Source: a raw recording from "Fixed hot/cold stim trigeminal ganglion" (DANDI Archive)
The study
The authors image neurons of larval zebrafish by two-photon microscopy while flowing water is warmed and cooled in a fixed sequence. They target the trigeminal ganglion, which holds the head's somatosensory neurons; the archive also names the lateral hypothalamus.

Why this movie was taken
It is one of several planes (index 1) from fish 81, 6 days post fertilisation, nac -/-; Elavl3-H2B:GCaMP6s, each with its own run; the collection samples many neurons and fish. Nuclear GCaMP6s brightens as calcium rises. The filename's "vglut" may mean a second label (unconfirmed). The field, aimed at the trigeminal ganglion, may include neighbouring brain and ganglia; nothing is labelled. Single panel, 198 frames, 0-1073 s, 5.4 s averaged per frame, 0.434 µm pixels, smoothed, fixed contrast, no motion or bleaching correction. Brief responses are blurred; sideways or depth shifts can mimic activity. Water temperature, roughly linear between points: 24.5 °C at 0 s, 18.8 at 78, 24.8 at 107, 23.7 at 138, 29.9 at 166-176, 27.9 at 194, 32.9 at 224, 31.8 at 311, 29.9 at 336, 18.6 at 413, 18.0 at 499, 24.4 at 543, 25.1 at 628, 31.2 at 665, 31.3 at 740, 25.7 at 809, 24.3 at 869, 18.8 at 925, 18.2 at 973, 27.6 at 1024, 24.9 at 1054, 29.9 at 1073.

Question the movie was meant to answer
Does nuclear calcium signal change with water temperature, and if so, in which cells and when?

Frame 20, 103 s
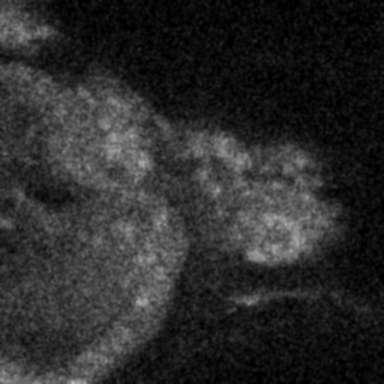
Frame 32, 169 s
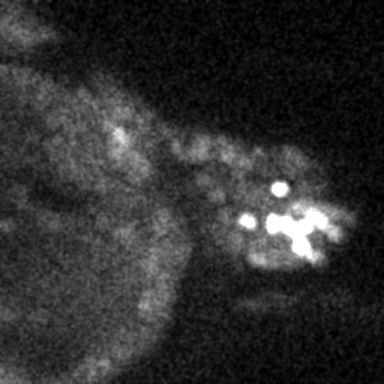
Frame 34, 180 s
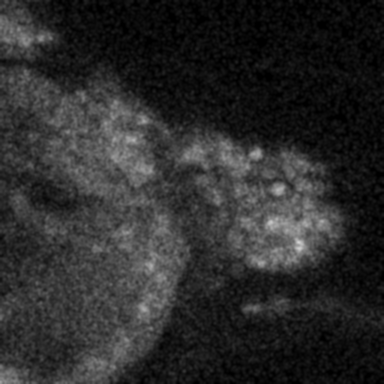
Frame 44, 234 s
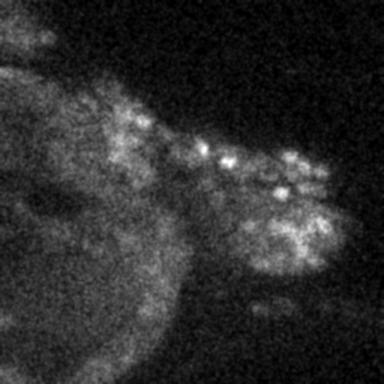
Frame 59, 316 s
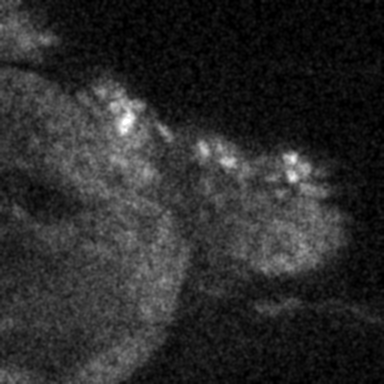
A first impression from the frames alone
The cold-excited neuron seems to shift its working point with the temperature it was adapted to. Seen: this position brightens near 22 °C in the first and third coolings, which start from about 24-25 °C water. Coming off the hot plateau it strengthens from about 343 s (29 °C), and again at 790-822 s (27 to 25.4 °C), then fades by 861 s as cooling slows, before lighting again at 893 s. It stays bright in steady cold with partial dimming and shuts off on rewarming. Inference: one neuron may report cooling relative to its recent temperature plus a slowly adapting cold signal, so absolute temperature alone would not predict it. Known: mammalian cold receptors can shift threshold with adapting temperature, and fish are reported to lack TRPM8, so the molecular sensor would be interesting. Caveat: the position is already moderately bright in heat, so two overlapping cells at slightly different depths could create the apparent shift.

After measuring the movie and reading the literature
One "shifting" cold neuron is probably two overlapping cells
A spot in a young zebrafish's facial sensory ganglion that seemed to be one cold-sensing neuron changing its set point is most likely two touching cells, one active in warm water and while cooling from it and one active below about 22 °C, although a spot elsewhere in the same fish's ganglion does seem to respond to cooling relative to recent temperature.

The question was whether one trigeminal neuron changes the temperature at which it responds to cooling according to the water it was adapted to. The test that would settle it, a volume recording, was not made. Within this plane, the position named behaves as two nuclei lying against each other.

The brightness changes are real, but the lit object is not the same each time. In 12 of 12 frames of cooling from heat it is narrow and inward; in 21 of 21 cold frames it is wide and about 3.6 pixels further out; unclipped frames agree. The surrounding tissue needs no shift between these epochs. Two sources learned from one half of the recording are both needed for the other. In a separate run at plane 0, the outer edge is dim relative to the inner in 11 of 12 frames of cooling from warm and bright in 21 of 21 cold frames.

Against this, a narrow footprint shifted by 3 pixels and smeared sideways imitates the wide one at r = 0.93-0.97. The quiet surround shows neither that shift nor a comparable sideways blur, but a depth change across a tilted nucleus cannot be excluded.

Unmixed, the cold source starts at 21.8, 23.3 and 21.9 °C, or at 20-22.6 °C in the second cooling by an edge method. Relative thresholds put the second at 24.6-26.6 °C, where the bright neighbour leaks in. So no shift to 27-29 °C is supported, while a shift of one or two degrees is unresolved; its trace is better fitted with a recent baseline than by temperature alone. The narrow source is itself history dependent: lit at 24.5-25 °C after heat, dark there after cold.

A lead remains elsewhere. In planes 3 and 4 (2 of 2 runs, probably one neuron, one fish) a nucleus silent in heat starts at 26-30 °C when cooling from about 32 °C but at 20-22.5 °C when cooling from 24 °C, goes dark when cooling slows and restarts. All four quadrants share this timing, though its centre wanders slightly and overlap is not excluded. Absolute temperature fails in both runs; a running baseline beats cooling rate clearly only in plane 3.

Adapting cold endings are established in mammals (PMC4591370), and false transients from neighbours are a documented hazard (PMC8815790). No source paper was found; the record reports no responses. Cause and sensor, including any role of TRPM8, are untested. I score the finding as an overlap artefact, with a lead beside it.

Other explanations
1. One nucleus with a history-dependent working point (about 4%). For: the summed signal looks like it. Against: shape and centre change in every classified frame with the surround still.
2. One nucleus changed by focus or within-average motion (about 6%). For: drift up to ~9 px, x-shift correlates -0.48 with temperature; shift plus x-blur fits r = 0.93-0.97; surround fine-detail contrast is lower in cold, 0.09-0.10 against 0.13. Against: that contrast box contained active warm cells; in quiet tissue it is 0.099-0.112 in cold and 0.117-0.119 in warm, and x gradients differ by at most ~11%; surround shift is 0 px. A depth change that swaps sections of a tilted nucleus is not excluded.
3. Two nuclei, the cold one with a modest shift of its own (about 25%, within the main explanation). For: temperature plus recent baseline fits its unmixed trace better than temperature alone (full R2 0.87 vs 0.62; held-out 0.78 vs 0.66 and 0.35 vs -0.08); it turns off on rewarming at 18.6-21.8 °C. Against: the two methods disagree on the sign of the cooling-2 shift.

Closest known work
PMC8815790 (opened), nearest to the main conclusion: a neuron's calcium trace can carry false transients from a laterally or axially adjacent cell, recognised because the lit shape does not match the neuron, and unmixed by targeted NMF. Same: pitfall and test. Differs: general method, no thermosensation. Nothing about the pitfall is new here.
PMC4591370 (opened), nearest to the side lead: mammalian cold endings fire on cooling, fall silent on warming, and a TRPM8 desensitisation model gives adaptation and hysteresis. Same in kind as the plane 3/4 nucleus; differs in animal, method and sensor. Its reference list names Fujita 2013 on ambient temperature shifting TRPM8 threshold (not opened). Left as new, if real: an in vivo example in a larval fish ganglion.
PMC7468449 (opened; only its reference list matched): cites Brenner 2014, on a dynamic set point for thermal adaptation via TRPM8 (PMC4197096 tried, not in the collection).
PMC10423815, PMC8456632: abstract openings only; zebrafish head mechanosensation and thermal behaviour.

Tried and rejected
Whole-field registration left residual motion near the ganglion; local registration was used instead after a software error. The automatic screen uses strict thresholds and missed the claimed cold nucleus itself (its only 'cold' hit in the main movie was another, slow signal), so its zeros in plane 0 and fish 59 are weak negatives. Its fish 45 hit (243,213) starts at 25.5 °C in cooling 2 and 19-20.4 °C in 1 and 3, but has no 800 s bump, so it is only partial support. The plane 4 baseline model gave held-out R2 0.61 one way and -8884 the other. Cooling-2 onset by fraction of peak (24.6 °C) and of 0.3 peak (26.6 °C) are biased by the bright neighbour, but they do run against 'no shift'. Surround contrast in a check included active cells and was repeated in quiet tissue. One plane 0 frame of 12 broke the edge rule.
Processing: 13 raw frames are averaged, then resized, smoothed 1.2 px and clipped. Averaging and smoothing merge touching nuclei and could help create the false single cell; within-average motion could widen a nucleus but was not seen in quiet surround. Clipping does not create the two shapes (unclipped frames agree). A single optical plane is the main limit.

